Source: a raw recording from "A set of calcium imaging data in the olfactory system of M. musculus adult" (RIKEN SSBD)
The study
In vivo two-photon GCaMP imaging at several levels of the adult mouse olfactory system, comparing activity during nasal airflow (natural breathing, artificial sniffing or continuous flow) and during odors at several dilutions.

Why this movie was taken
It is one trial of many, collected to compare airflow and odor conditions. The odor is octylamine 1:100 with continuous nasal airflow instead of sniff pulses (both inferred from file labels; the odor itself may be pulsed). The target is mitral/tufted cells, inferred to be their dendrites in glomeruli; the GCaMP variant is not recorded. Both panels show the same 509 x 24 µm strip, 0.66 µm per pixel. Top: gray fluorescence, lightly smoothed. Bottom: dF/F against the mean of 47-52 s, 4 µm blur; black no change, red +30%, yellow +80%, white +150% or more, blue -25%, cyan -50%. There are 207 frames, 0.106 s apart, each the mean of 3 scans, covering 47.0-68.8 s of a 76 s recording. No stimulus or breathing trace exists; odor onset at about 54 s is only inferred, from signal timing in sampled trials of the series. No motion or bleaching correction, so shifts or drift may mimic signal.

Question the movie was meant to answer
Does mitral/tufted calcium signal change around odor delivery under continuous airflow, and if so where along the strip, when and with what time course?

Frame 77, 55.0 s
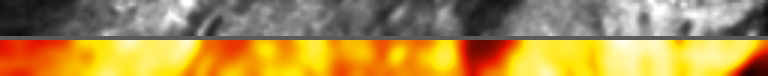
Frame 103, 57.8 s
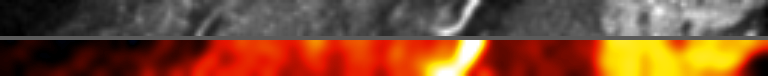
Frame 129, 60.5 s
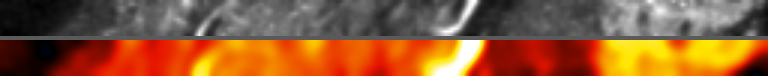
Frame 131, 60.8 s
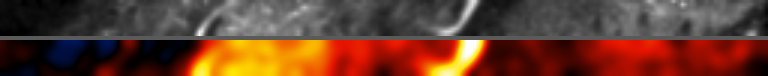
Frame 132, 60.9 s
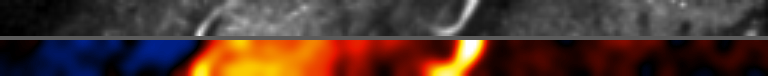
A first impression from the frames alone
One process misses the first odor volley, then locks into about 8 s of near-unmodulated high calcium that outlasts the wave train. Seen: at 54.7-55.0 s almost the whole strip lights up, but the course of the curved process is among its weakest parts. The process emerges near 55.4 s, reaches the display ceiling by 55.9 s, scarcely follows the 0.61 s waves, stays near or above +150% until about 63 s and is almost gone by 67.5 s. Known: the decay in small bursts before onset took well under 1 s, so slow sensor or calcium clearance alone does not explain a tail of several seconds. Inference: one cell may be held back at first, for example by feedforward inhibition, and then turn repeated volleys into persistent firing (plateau potential, recurrent excitation or self-sustained bursting). Such a cell would report that odor was present rather than each pulse.

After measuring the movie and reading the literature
One branch stays bright seconds after odor waves
In three of three odor trials at one site in a mouse smell center, the same thin nerve-cell branch gave no clear response to the first wave, then became bright and nearly steady and took more than six seconds to fade after its neighbors' odor waves stopped; in the one trial with rhythmic airflow it kept re-brightening with the rhythm while fading, which slow calcium clearing alone cannot do.

What could not be tested comes first. There is no odor trace, blank, other odor, electrophysiology or red label, so neither the cause of the long tail nor that of the late start was tested. The decay control came out weaker than the first reader, and my first version, assumed: pre-odor bursts halve in 0.21-0.53 s, the low tail in 0.53-1.17 s.

The observation holds for one process in 3 of 3 trials of the same strip. The right glomerulus rises near 54.6 s, while the process gives no clear first-wave rise and crosses threshold at 55.3-55.5 s, around the second wave. Any first-wave response is about 5% of the later peak or less; an apparent dip depends on neuropil subtraction. The process then climbs to about +750% raw dF/F in the main movie, mostly unclipped in the gray panel. During the train it follows the 0.6 s rhythm by 1.7-2.6%, against 26% for the right glomerulus. When the waves stop it loses 16-22% promptly, and then fades over more than 6 s. It is therefore a five-second plateau with a declining tail, not a locked eight-second state.

Does the tail reflect activity? In the periodic trial, yes, very probably: brightness climbs again every cycle, with amplitude near 0.05 in both halves of the tail under every subtraction tried. In the two continuous trials there is no such rhythm, and saturation with slow clearance remains possible; the prompt drop and the poor fit to the train level speak against it.

Could processing have made this? Averaging three scans weakens a 0.6 s rhythm by only 5%, so it cannot flatten 26% to 3%. Light smoothing mixes neighbors but these are near baseline in the tail. The narrow strip hides where the process goes, and the excerpt ends before the periodic tail is over. Display scaling exaggerates flatness in the color panel only. Motion is at most 1 px in the continuous trials.

Residual octylamine on a sensitive glomerulus and self-sustained firing both remain open. A second process does not behave alike: it is modulated 15-19% and has no tail beyond its neighbor. The claim thus covers one process. That it signals odor presence rather than pulses is untested inference.

The nearest paper I opened, PMC6597857, reports diverse mitral/tufted latencies and durations. The probably closer afterimage paper, PMC3761593, and the presumed source could not be opened. I rate this an ordinary-to-moderate new case; the only less ordinary lead, post-odor airflow locking, rests on one trial.

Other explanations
1) Residual octylamine on a sensitive glomerulus (0.45 as the drive): for, a left glomerulus also stays raised after the train and the periodic tail follows the flow; against, right and far-left glomeruli fall abruptly at 60.7 s, which suppressed or high-threshold glomeruli could also do. Not testable: no odor trace.
2) Sensor saturation plus passive clearance: rejected as the sole cause in the periodic trial; 0.25 in the continuous trials. For: tail falls slowly then faster, a logistic describes it at 0.91 and 0.93 /s, and at the lowest levels main halves in 0.53 s, near burst speed. Against: prompt 16-17% drop at wave end; fitted maxima 0.54 and 0.48 fall short of train levels 0.66 and 0.62. Saturation as a contributor to the flat plateau: 0.5, because relative modulation grows as the periodic signal falls.
3) Motion or focus (0.03): shifts at most 1 px; unlike neighbors; 3/3 trials. No red channel, so small focus effects are not excluded.
4) Neuropil bleed (0.03 for plateau and tail): neighbors are near baseline while the process is about +5; but bleed does affect the small train modulation and first-wave values.
5) Display clipping (0.02): gray panel mostly unclipped.

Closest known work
Nearest opened: PMC6597857 (passages): mitral/tufted responses to single inhalations differ in latency and duration, even among sister tufted cells. Same: cell-specific timing. Different: single inhalations; the passages I read show no multi-second tail.
PMC8474650 (passages): 438/500 output glomerular measurements respond quickly and return to baseline after odor; others are on/off, slow or suppressed. Different: glomeruli, not one process.
PMC4672005, PMC5719977 (passages): adaptation and background studies; no matching example in the passages.
Not openable: PMC3761593, Patterson 2013, known only by its title, persisting odor afterimage evolving after the first breath, probably the closest; PMC6772924, Carlson 2000, title reports long-lasting mitral depolarizations.
Abstract only: PMC3578271, onset and offset coding by juxtaglomerular neurons.
Left as new: one process traced through three trials, with missed first wave, weakly modulated plateau and, in one trial, flow-locked tail.

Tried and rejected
Results against my reading: (a) my first decay comparison used one fast segment of one burst (0.2 s); measuring all detected bursts gives 0.21-0.53 s, so tail slowing is about 3-fold or less at matched low levels, and nearly absent at 0.12 to 0.06 in main. (b) The first-wave dip appears only with left-side subtraction, so inhibition is dropped. (c) The left process does not share the behavior: 15-19% train modulation, no tail beyond its neighbor (+0.02, -0.03, -0.03); I earlier counted it as support for residual odor and withdraw that. (d) No tail rhythm in either continuous trial. (e) A saturating passive decay describes the continuous tails roughly. (f) Periodic pre-odor rhythm is not strictly zero. Technical: unrestricted phase correlation wrapped and was replaced; checks failed on the periodic movie and were redone in a check. Upper/lower ROI correlations share a subtractor and were not used.

